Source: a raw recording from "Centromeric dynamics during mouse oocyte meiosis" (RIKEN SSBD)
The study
Raw confocal time-lapses of mouse oocytes in meiosis, made to follow SUMO, PIAS ligases (which attach SUMO), Sgo2 and PP2A at centromeres, and centromeric cohesion. Rec8 is a meiotic cohesin subunit that separase can cut.

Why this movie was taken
It is one of eight listed recordings of dominant-negative PIAS tethered to kinetochores through CENP-C, four with a Rec8 fragment that is cleavable by name and four with a non-cleavable one. This oocyte expresses the non-cleavable form, mNeonGreen-PIAS(dn)-Rec8f(nc)-CENP-C; "mut" in the file name fits this. Left: fluorescence, green for the fusion and magenta for H2B-mCherry (chromosomes), a maximum projection of 10 planes 2.6 µm apart, so depth is lost. Right: transmitted light, middle plane only. Field 30 µm, 0.119 µm per pixel; 161 frames about 5.86 min apart, 0 to 937.1 min. The stage at time zero is not recorded. Eleven frames are missing (black). Whole-field jumps are probably re-centring. Images are smoothed, gamma 0.8, with fixed contrast per channel; a weak channel may show mostly background. Bleaching is uncorrected. The movie was not chosen for what it shows and may be uneventful.

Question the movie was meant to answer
Where and when is the tethered fusion detectable, and how do the chromosomes behave over the recording when its Rec8 fragment is non-cleavable?

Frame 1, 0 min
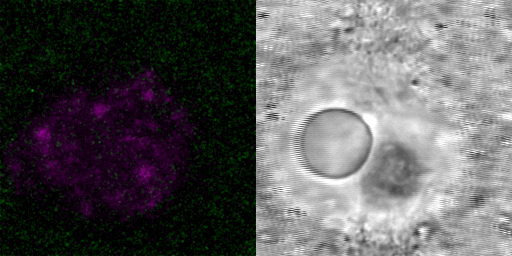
The mouse oocyte is probably still in prophase I arrest, with an intact nucleus (germinal vesicle) and uncondensed chromosomes. H2B-mCherry fills a broad region about 20 µm across instead of marking compact bivalents, and its few brighter foci are probably clustered heterochromatin. In transmitted light this region is largely smooth amid granular cytoplasm. The sharp sphere about 8 µm wide is probably the nucleolus, since two H2B foci lie near its rim in projection, though an injection oil droplet is possible. The darker body beside it is unidentified.

On resuming meiosis, an oocyte normally breaks down its nucleus, condenses its bivalents and aligns them on a spindle. Separase then cuts arm Rec8, letting homologs part, while Sgo2-PP2A protects pericentromeric Rec8 so sisters stay joined until meiosis II; Rec8 at the centromere core is nevertheless cut in meiosis I in mouse oocytes (PMC8629431).

The fusion should bring dominant-negative PIAS to kinetochores through CENP-C, probably to block local SUMO attachment. Its Rec8 fragment presumably serves as a linker: separase might cut a cleavable one at anaphase I, unless local protection prevents it, whereas this one should keep PIAS(dn) tethered. The oocyte's own Rec8 should remain cuttable.

The fusion forms no centromeric foci yet. Its faint channel is weaker over the nucleus than over the cytoplasm, which fits a little fusion kept out of the nucleus, although cytoplasmic autofluorescence could look the same.

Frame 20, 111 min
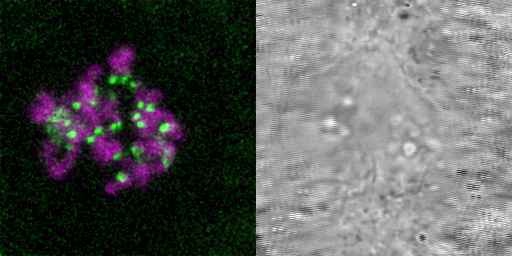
The oocyte has resumed meiosis: its nucleus breaks down between 88 and 94 min, and it is now probably in early prometaphase I. Two smooth spheres remain in the nucleus until 88 min, when both have shrunk from about 8 to 7 µm, and both are gone by 94 min, although a faint wavy outline, probably remnant envelope, still surrounds part of the chromosome region at 111 min. This joint loss favours nucleoli over oil droplets, so the unidentified dark body at 0 min was probably a second nucleolus out of focus. Rising CDK1 activity normally drives this step.

Nuclear H2B signal rises gradually before breakdown, probably through both condensation and continued H2B-mCherry accumulation, and chromatin then contracts sharply between 88 and 94 min. By 111 min H2B marks separate bodies, including a loop that may be a ring bivalent.

The fusion is barely detectable on chromatin at 94 min, forms clear foci by 100 min and brightens further by 111 min, fitting CENP-C targeting to kinetochores. Its appearance within about 6 min of breakdown suggests that the envelope had kept cytoplasmic fusion from the chromosomes, though faster translation or CENP-C binding could contribute. Many foci lie close together in twos or line the central gap, but no metaphase plate has formed. Rec8 cleavage is not yet tested.

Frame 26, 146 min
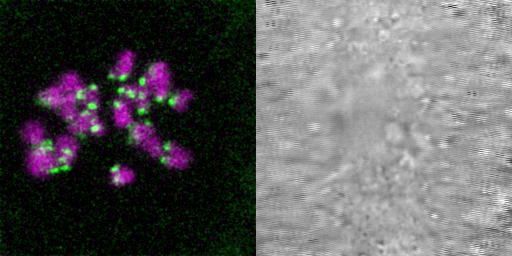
The oocyte is progressing through prometaphase I, with its chromosomes individualising but not yet congressing. H2B bodies become more compact, and gaps open between them. One small body stands clear of the rest from 123 min, and the loop seen at 111 min is no longer recognisable after that frame, through either compaction or rotation. The group spreads slightly, from about 17 to 20 µm across, into clusters around a chromatin-poor region. Condensin-driven compaction probably shortens the bivalents, while growing microtubules may push them outward, as in other mouse oocytes, but no spindle marker tests this.

The fusion stays in discrete foci at chromosome edges, without a clear change in brightness. The outermost body carries two foci at its inward-facing end at 141 min, so it is not visibly stretched between opposite poles.

The wavy outline, about 17 µm wide, still encloses the chromosomes at 117 min and fades by 141 min, so remnant envelope probably outlasts the nucleoli by well over 20 min.

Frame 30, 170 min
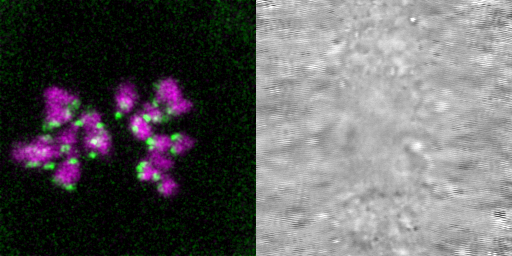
The oocyte is still in prometaphase I, and its chromosomes rearrange around the central space without forming a plate. The small outlying body approaches its nearest neighbours gradually, roughly halving a gap of about 6-7 µm, and by 170 min touches their group in projection. With it gone from the lower side, the chromosomes form two irregular groups, while their overall spread stays near 20 µm. This is unlikely to be anaphase: the groups already existed at 146 min, and no aligned plate preceded them. They may be opposite sides of a ring flattened by projection, like the prometaphase belt that assembles around the early spindle in other mouse oocytes.

The fusion persists as discrete foci without a clear brightness change. Many still face the central space, fitting centromeres drawn toward microtubules there. On the formerly outlying body, foci spread around its edge from 164 min, perhaps through rotation or changing attachment, although neighbours now overlap it. Stable biorientation is not evident, and Rec8 cleavage remains untested.

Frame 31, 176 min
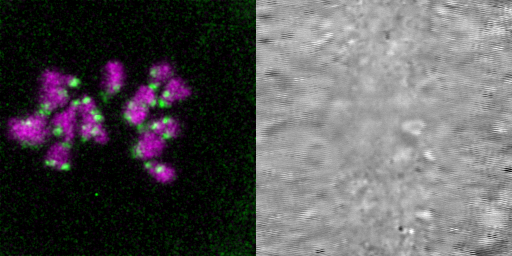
The oocyte remains in prometaphase I: its chromosomes turn and jostle locally but do not congress. The two groups keep their overall spread of about 21 µm and the gap between them, and their joint shift matches that of the cytoplasm, so it is not spindle-driven movement.

Within the groups, individual bodies reorient. In the group on the left, overlapping chromatin now resolves into two elongated bodies that diverge from a shared apex, where two foci have come closer together. The body between the groups shifts by about 1 µm relative to the cytoplasm. Kinetochores are probably making and losing microtubule contacts, although rotation or drift in depth could look similar.

The fusion stays at chromosome edges, fitting continued CENP-C tethering. Some foci brighten while others fade, probably because kinetochores move between the widely spaced planes rather than gaining or losing protein. Separase activity remains untested.

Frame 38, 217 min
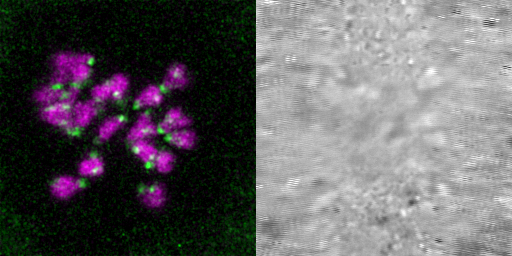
The oocyte remains in prometaphase I, with its chromosomes separating from one another and at least one probably coming under pull from both ends. The gap between the two groups narrows as chromosomes move into it, which further weakens an anaphase reading. The array becomes rounder, about 18-19 µm across, without forming a plate. About 17 bodies can be told apart, fitting mostly intact bivalents (a mouse oocyte has 20) with some overlap.

One slender central chromosome carries foci at opposite ends about 4 µm apart at 205 and 211 min, as expected if homologous kinetochores are pulled apart while arm cohesion holds. By 217 min its lower focus dims and it looks slightly shorter, so this attachment may be unstable, or the chromosome may have tilted in depth. Two rounder bodies move away from the main cluster, and the lowest body keeps paired foci on its inward side; these show no clear two-ended stretch.

The fusion persists at chromosome edges, with no sustained brightness change. Rec8 cleavage remains untested.

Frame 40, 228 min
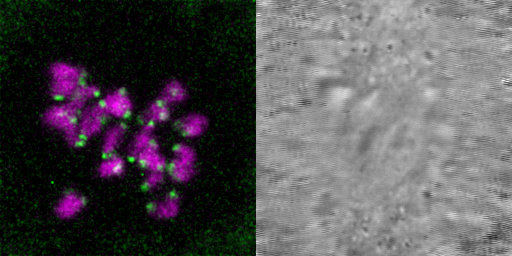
The oocyte is still in prometaphase I, but its chromosomes are moving independently, probably as kinetochores gain and lose microtubule contacts. Of the two rounder bodies outside the main cluster, one moves inward by roughly 3 µm relative to the rest and almost touches the slender chromosome. The other stays outside, so the distance between their centres grows from about 4 to 6.7 µm. The array remains 18-19 µm across, with no plate.

The slender chromosome again has a bright lower end, with two close foci there, while its upper focus dims. Its ends remain about 4 µm apart, so the dimming at 217 min was more likely a depth effect than lost attachment. On the lowest body, the two inward-side foci spread steadily from about 1.3 to 3 µm apart. Its homologous kinetochores may be coming under diverging pulls, though rotation could look the same.

The fusion remains in foci at chromosome edges, and nothing yet indicates separase activity.

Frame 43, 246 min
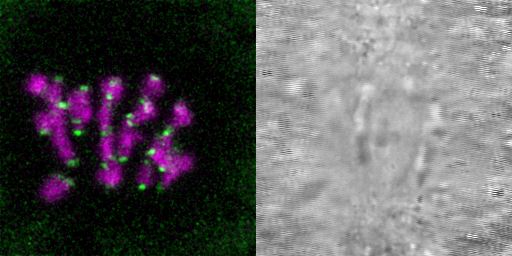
The oocyte is late enough in prometaphase I that several bivalents are probably bioriented, with homologous kinetochores pulled toward opposite poles of an increasingly bipolar spindle. By 240 min, chromosomes at several places in the array point along roughly the same axis, and by 246 min the alignment is clearer. The fusion marks opposite ends of several, about 4-5 µm apart. One rounder body next to the slender chromosome has lengthened, its foci parting from about 2.5-3 to over 4 µm. Because these chromosomes stretch without separating, their arm cohesion is probably intact.

The array shortens along this axis from about 18.5 to 15 µm but stays almost 20 µm wide, which suggests congression has begun. The lowest body joins its neighbours by 240 min, while one outlier still has its foci facing the array, without end-to-end stretch. Chromosomes still lie end to end, so no plate exists. Transmitted light shows a smooth, granule-poor zone consistent with a spindle, but no marker confirms it.

The fusion shows no sustained loss, and separase activity remains untested.

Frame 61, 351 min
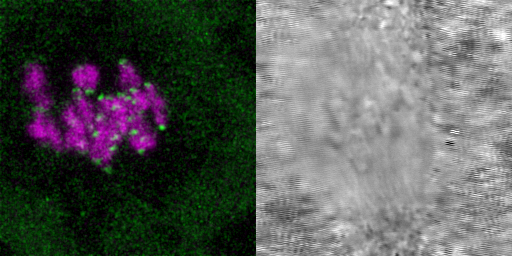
The oocyte is still in prometaphase I: congression draws most chromosomes together but does not complete a plate. Between 246 and 299 min the array narrows from nearly 20 to about 17-18 µm and most gaps close. At 299 min many chromosomes lie parallel, with fusion foci lining one poleward edge and a row across the middle, as if bivalents are stacked in two tiers. Thereafter this order loosens, through chromosome oscillation or a change in spindle tilt. The core stays about 9-10 µm deep, and some chromosomes remain outside it. At 351 min one has both foci facing the core, suggesting incomplete biorientation.

Faint striations along the chromosome axis in transmitted light, with granules gathered at both ends, strengthen the case for a bipolar spindle. About 4.3 h after nuclear breakdown, an incomplete plate need not mean delay in mouse oocytes.

The fusion keeps its foci, but they weaken: their contrast above their surroundings falls by roughly a quarter, while diffuse signal in the surrounding cytoplasm nearly doubles. H2B does not fade in parallel, so this is not a general loss of focus; slow exchange from CENP-C sites, bleaching of mNeonGreen or saturation of a fixed number of sites could each contribute. No two masses separate, so separase activity remains untested.

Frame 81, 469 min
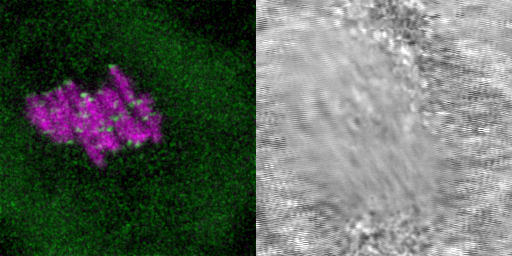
The oocyte brings its remaining outliers into the main group and approaches metaphase I, though alignment is still incomplete. The three bodies outside the core move inward by 369 min and merge with it by 392 min, probably as their kinetochores gain attachments to both poles. The chromosomes then form a denser band about 15-16 µm wide, its core about 5-6 µm thick and its projecting chromosomes taking it to 9-10 µm. The band does not thin steadily between 410 and 469 min, and individual bodies project from either side, suggesting continued oscillation. At 469 min a slender one, about 5 µm long, carries foci at its outer tip and near its inner end, fitting a stretched bivalent with arm cohesion intact.

Transmitted-light striations sharpen at 410 min, then tilt with the chromosomes by 451 min, so the whole spindle is probably rotating.

The fusion remains at kinetochores, but its foci keep weakening slowly, to about half their early prometaphase contrast, while cytoplasmic signal rises further. Because no anaphase has begun, this slow decline cannot be separase cutting a linker at homolog separation; exchange or bleaching is more likely. About 6.4 h after nuclear breakdown, homologs have not separated and separase activity remains untested.

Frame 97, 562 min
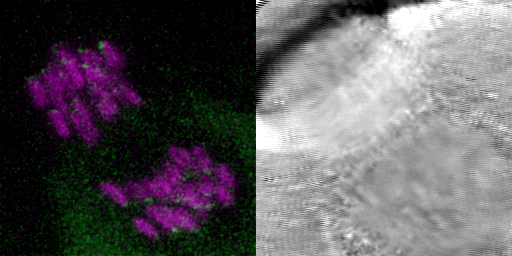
The oocyte enters anaphase I, about 7.8 h after nuclear breakdown. From 469 to 551 min chromosomes still oscillate in a thick, uneven band, while transmitted-light striations sharpen into a clear spindle. At 556 min the band abruptly lengthens along the spindle, from about 9 to 12 µm, with fusion foci toward its outer edges, so homologs are probably beginning to part. By 562 min H2B marks two masses with centres about 16-17 µm apart along that spindle axis, with no chromosome bridging the gap in projection. APC/C activation has probably released separase to cut arm Rec8; individual chromosomes in each mass cannot be counted to confirm equal segregation.

The tethered fusion therefore did not prevent homolog separation. Its foci persist in both masses, some on poleward edges with arms trailing toward the midzone, so PIAS(dn) is still on kinetochores. Three oocytes carrying the cleavable form also keep foci as their homologs part, so persistence alone does not show that this linker resists separase. Foci had weakened slowly throughout metaphase and dim again here, but so does H2B, so partial loss cannot be judged.

The cortex-side mass lies in a smooth bulge, separated from the rest by a line of granules, probably the emerging first polar body. Completed cytokinesis is not evident.

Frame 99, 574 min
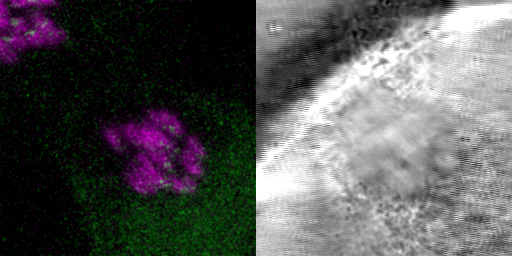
The oocyte continues anaphase I and is extruding its first polar body. The chromosome masses move further apart, from about 16-17 µm at 562 min to at least 20 µm at 568 min and more than 21 µm at 574 min, when the cortex-side mass is partly out of view. Spindle elongation probably drives this, with the cortex bulging around the outgoing set.

A bright, granular boundary now crosses between the masses in transmitted light, and the smooth zone surrounds the set staying in the oocyte. This fits a cleavage furrow, but no membrane marker shows it closing.

The retained chromosomes gather from about 15 to 12 µm across. Their trailing arms become harder to separate and the outlying chromosomes draw in, as expected when arms shorten and kinetochores converge on a pole. No lagging chromosome is visible.

The fusion keeps foci in both sets at least 12 min into anaphase, so tethering continues while separase is probably active. Because oocytes with the cleavable form do the same, this may reflect a Rec8 fragment that is poorly cut or protected at kinetochores in either form, not only the non-cleavable sequence.

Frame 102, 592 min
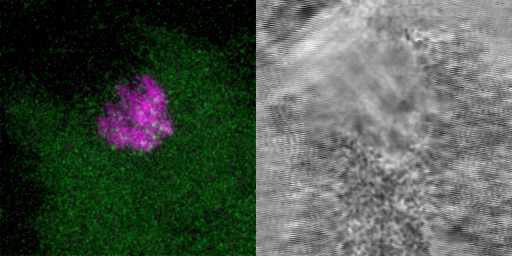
The oocyte is completing anaphase I, or entering telophase I, and its retained chromosomes are drawing into one compact mass. H2B narrows steadily from about 12 µm across at 574 min to roughly 9 µm at 592 min; the gap and outlying arm at one side close, and the signal looks denser. Kinetochores converging on the pole and shortening arms could both contribute, although the mass may also be turning in depth. No chromosome trails toward the polar body, and nothing suggests decondensation or nuclear re-formation.

Fine striations appear by 580 min in the smooth zone between the retained set and the cortex, running toward the departed set, so midzone microtubules probably still link the two. The polar-body set is out of view, and closure of the furrow cannot be judged.

The fusion keeps its foci about 30 min after homologs parted, many along the inward, poleward edge. PIAS(dn) therefore stays at kinetochores through anaphase I, although oocytes with the cleavable form keep foci for at least as long, so this does not yet distinguish the two linkers.

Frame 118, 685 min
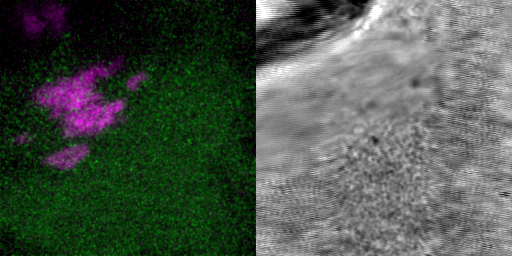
The oocyte moves directly from meiosis I into meiosis II: its retained chromosomes open out without visible decondensation or nuclear re-formation. The compact mass becomes a crescent by 609 min and an arched group by 638 min. At 656 min it is a strip about 3 µm wide and at least 20 µm long, lying along the cortex. Because the transmitted-light striations run roughly parallel to it, chromosomes are probably spread along a new spindle rather than aligned across it. By 685 min the strip has broken up into irregular clusters and small separate bodies. This fits prometaphase II, but premature loss of centromeric cohesion, releasing single chromatids, is a real alternative that projection cannot settle.

Dim polar-body H2B reappears beyond the cortical edge, supporting completed extrusion.

The fusion remains in clear foci until 650 min, when about ten still line the elongating group; only a few weak ones are left at 656 min, and later almost none stand out above the diffuse signal. Oocytes with the cleavable form lose most of their contrast after a similar delay, roughly 80-100 min after homologs part, so separase cutting the linker is unlikely to be the cause. CENP-C turnover, degradation, bleaching or lower contrast may explain the loss; continued tethering is no longer demonstrable.

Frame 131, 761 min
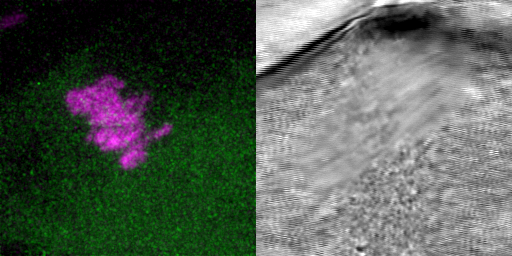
The oocyte assembles its meiosis II chromosomes across a clear bipolar spindle, so it is in late prometaphase II and approaching metaphase II. Most of the bodies scattered at 685 min rejoin the main group by 709 min. By 738-750 min individual chromosomes lie in parallel, along the transmitted-light striations. At 761 min H2B forms a band about 12 µm long and 6-7 µm thick, roughly perpendicular to the striations. One slender body still projects poleward, so alignment is incomplete. Striations and chromosomes tilt together relative to the cortex from about 726 min, probably as the spindle rotates.

This order supports the prometaphase II reading at 685 min and weakens wholesale loss of centromeric cohesion, because sister pairs normally need cohesion to biorient. Some single chromatids could still be hidden in the thick, uneven band.

The fusion shows mostly diffuse signal, but a few weak foci cluster on the chromosomes at 738 min, suggesting that a residue stays at kinetochores near the limit of detection. No sister separation is visible.

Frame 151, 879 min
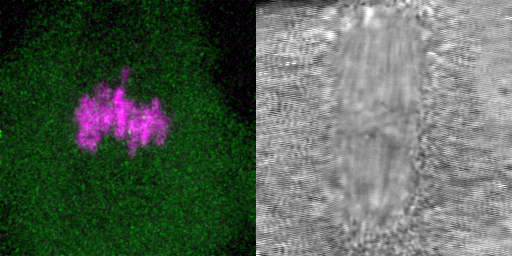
The oocyte holds a near-metaphase II state: its chromosomes stay gathered at the spindle equator but never settle into a thin plate. By 879 min H2B forms an uneven band about 11 µm wide and mostly 5-8 µm thick, midway along a striated spindle roughly 24 µm long. Small bodies repeatedly stand out on both sides. One separates from the edge of the band on the side away from the cortex at 785-791 min, then returns by 814 min. Another lies about 9 µm from the band's centre toward the cortical pole at 820 min, moves in and out until 855 min, and rejoins by about 873 min; at 879 min only a slender projection remains. These are probably chromosomes with unstable attachments being corrected, but single chromatids freed by partial loss of centromeric cohesion could look the same.

Spindle and chromosomes turn together by about 50°, steepening relative to the cortex.

No second anaphase occurs about 5 h after the first, consistent with the cytostatic (Emi2) arrest that normally holds mouse oocytes until fertilization, though incomplete alignment could also delay it.

The fusion shows only isolated weak foci over the chromosomes at 820 and 879 min, so kinetochore tethering remains unproven.

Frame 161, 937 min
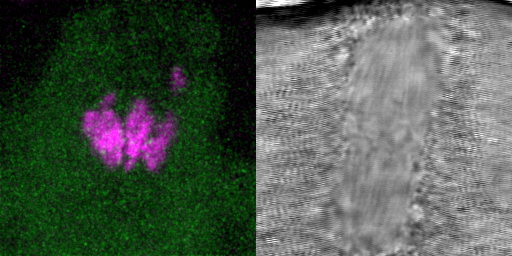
The oocyte still fails to hold every chromosome at the metaphase II equator. Most H2B stays in a band about 11 µm wide but up to 9 µm thick, now split by clefts into clumps elongated along the spindle. Meanwhile, small bodies make excursions toward both poles. One stands 5-6 µm out on the cortical side from 884 min, and a second joins it there at 896-908 min. At 920 min one lies on the opposite side, reaching about 12 µm from the band's centre by 925 min, close to that pole, and at 937 min another stands apart cortically. These are probably sister pairs or single chromatids with attachments to one pole only. Repetition makes partial loss of centromeric cohesion more plausible, but their sisters cannot be identified.

The spindle remains bipolar, nearly perpendicular to the cortex with one pole close beneath it. Without bulk chromosome separation over 6 h after anaphase I, arrest or delay persists.

The fusion shows only weak, transient foci. Kinetochore tethering is therefore clear from about 100 to 650 min, through anaphase I, but marginal in meiosis II. Similar excursions are frequent in one other oocyte with this form and rare in three with the cleavable form, which suggests a link to the non-cleavable linker without proving it.

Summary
The oocyte passes from a probable prophase I arrest through meiosis I into a prolonged meiosis II. Its nucleus breaks down between 88 and 94 min, probably driven by CDK1, and its chromatin condenses into separate bodies by 111 min. The chromosomes first surround a central space. From about 205-246 min, fusion foci at opposite chromosome ends suggest that bivalents are being stretched across a bipolar spindle. Congression continues for hours, with late outliers and an uneven band. The band lengthens along the spindle at 556 min and has split into two masses by 562 min, probably after separase cuts arm Rec8, and one mass goes to a first polar body. The retained set compacts by 592 min, then reopens without visible nuclear re-formation. It spreads into a strip along the cortex at 656 min, scatters by 685 min and gathers across a second spindle by 761 min. Individual bodies keep leaving this band, and no second anaphase occurs by 937 min.

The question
The movie answers this partly. The fusion forms no foci while the nucleus is intact, is barely visible on chromatin at 94 min and is clear in chromosomal foci from 100 min. Their contrast peaks near 120-170 min, then falls slowly to less than half before anaphase, while cytoplasmic signal rises. Foci persist through homolog separation to 650 min; afterwards only weak, intermittent ones remain, so tethering in meiosis II is marginal. Persistence through anaphase fits a linker that separase does not cut, but three oocytes with the cleavable form also keep foci through anaphase I, so it does not show what non-cleavability adds. Chromosomes condense, congress slowly, complete anaphase I and re-form a bipolar array, but some remain misaligned through 937 min. Kinetochore identity is inferred from CENP-C targeting.

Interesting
1. Small bodies leave the meiosis II band repeatedly, toward the cortical pole (820-937 min) and also away from it (785-808 and 920-925 min). Detached bodies appear in most late frames here and in a second non-cleavable oocyte, but in few frames of three cleavable ones; another non-cleavable oocyte, viewed along its spindle, is hard to compare. The difference is clear but rests on few oocytes, and whether the bodies are sister pairs with faulty attachments or prematurely separated chromatids is not known. Chromosome spreads with centromere counts and Sgo2 and Rec8 staining in both groups could decide.

2. Fusion foci weaken over hours before anaphase, regain no lasting strength and largely disappear between 650 and 656 min while diffuse signal remains. Cleavable-form oocytes follow a similar course, so separase is an unlikely cause; CENP-C turnover, degradation, bleaching or low contrast could each contribute. Photobleaching recovery, lower-dose imaging and CENP-C staining would separate these.

3. The meiosis II spindle ends nearly perpendicular to the cortex without anaphase, whereas mouse metaphase II spindles usually lie parallel and rotate after activation (PMC8448345). Cortical anchoring may be weakened, or the egg may be partly activated. The orientation is moderately certain. Three-dimensional tubulin and actin imaging, calcium recording and unmanipulated controls would test this.

